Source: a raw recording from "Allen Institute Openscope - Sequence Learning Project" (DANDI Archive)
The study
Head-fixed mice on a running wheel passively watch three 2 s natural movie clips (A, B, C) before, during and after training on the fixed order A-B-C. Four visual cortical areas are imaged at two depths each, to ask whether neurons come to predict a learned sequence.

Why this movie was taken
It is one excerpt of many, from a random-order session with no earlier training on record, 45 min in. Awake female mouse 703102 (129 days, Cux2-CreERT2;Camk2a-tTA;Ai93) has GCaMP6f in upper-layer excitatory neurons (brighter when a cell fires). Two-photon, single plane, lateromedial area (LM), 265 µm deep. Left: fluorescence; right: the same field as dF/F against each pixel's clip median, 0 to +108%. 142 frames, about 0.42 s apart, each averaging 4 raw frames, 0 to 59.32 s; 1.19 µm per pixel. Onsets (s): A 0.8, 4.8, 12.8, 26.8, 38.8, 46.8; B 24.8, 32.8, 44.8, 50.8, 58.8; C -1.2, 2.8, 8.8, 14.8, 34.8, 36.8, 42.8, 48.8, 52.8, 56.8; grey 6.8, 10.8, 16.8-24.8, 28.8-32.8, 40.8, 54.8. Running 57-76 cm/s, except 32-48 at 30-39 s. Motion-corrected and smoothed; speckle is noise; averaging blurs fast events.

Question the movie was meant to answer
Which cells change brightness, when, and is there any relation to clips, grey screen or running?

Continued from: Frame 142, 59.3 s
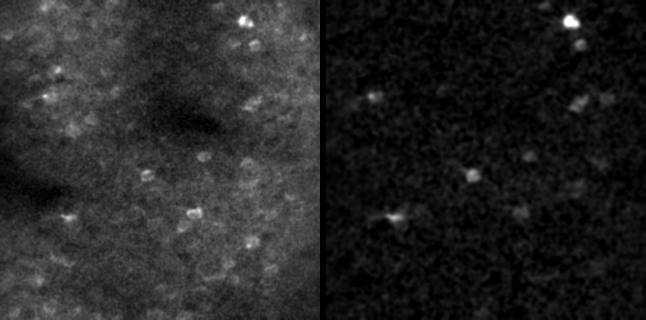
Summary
Upper-layer LM neurons report spiking through calcium binding to GCaMP6f. Usually only a few were strongly active at once, and membership changed within seconds. A central neuron fired in C (0.0 s), and a lower-left neuron burst repeatedly with calcium in its dendrites (11.4, 17.7, 36.2, 41.7, 55.5 s), usually peaking within 1 s of a change to grey. A top-left neuron stayed bright through much of the long grey screen (18.5 to about 24.4 s), showing that strong activity needs no clip. A lower-edge neuron carried its activity from grey through B into A, fading smoothly, while the rest of the sheet was nearly silent (27.3 s). More cells were active during slower running, most of all at 38.3 s. After fast running resumed, a right-edge neuron fired in a second A, an upper-right neuron in two Bs (46.3, 51.7 s), and the central neuron again in two successive Cs (54.7, 58.1 s). All five Bs were followed by a diffuse brightening of the field. This fits sparse firing shaped by visual input, internal drive and each cell's recent activity, though their shares cannot be separated here.

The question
Partly. The movie shows which cells brighten and when: lower-left at 36.2 s, upper-right and lower-edge at 46.3 s, top-right at 59.3 s. The clearest stimulus links lie outside the somata. Background fluorescence rose about 5% starting 0.4-0.6 s after every B, and less after most Cs. Thin segments right of centre peaked only in grey (7.6, 11.8, 17.7, 20, 22.7, 31.6, 42.5, 56.4 s), though not in every grey presentation. Single-cell links are weaker: a central neuron for C (strong in 3 of 10), a second upper-left neuron 1.4-1.7 s into C (3 of 10), an upper-right neuron for B (clear in 2 of 5) and a right-edge neuron for A (2 of 6). With so many cells compared, some could be chance. Grey neither silences nor uniformly activates the sheet. Running does not explain which cells fire: near-silence at 27.3 s and several active cells at 46.3 s both occur at fast speed. One slow episode cannot settle gain effects. Resting cells kept position and shape, so focus shifts are an unlikely cause. Learned prediction is not tested.

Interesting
1. The background rise after B was larger in bright neuropil than in vessel shadows, but present in both. It probably pools activity of many dendrites and axons; in V1, neuropil responds more reliably than nearby somata (PMC5519560). Two other recordings from this mouse, in AM and later in LM, also brighten after B. Screen light could add to it. Imaging with the laser off, or the clip shown while a calcium-insensitive label is imaged, would separate them.

2. The grey-linked segments brightened together with a spot about 150 µm away, suggesting one branching axon or neurite whose parent cell prefers grey or clip offset. The timing is well supported, the identity is not. Grey periods of varied length and luminance, with the process traced to its soma, would test it.

3. Calcium filled dendrites during the strongest somatic events and fell sooner than in the soma (36.2 to 36.6 s). Back-propagating or dendritic spikes could explain the filling; thin processes also clear calcium faster. The pattern is well supported, the mechanism is not. Faster imaging of soma and dendrites, ideally with voltage recording, could separate them.

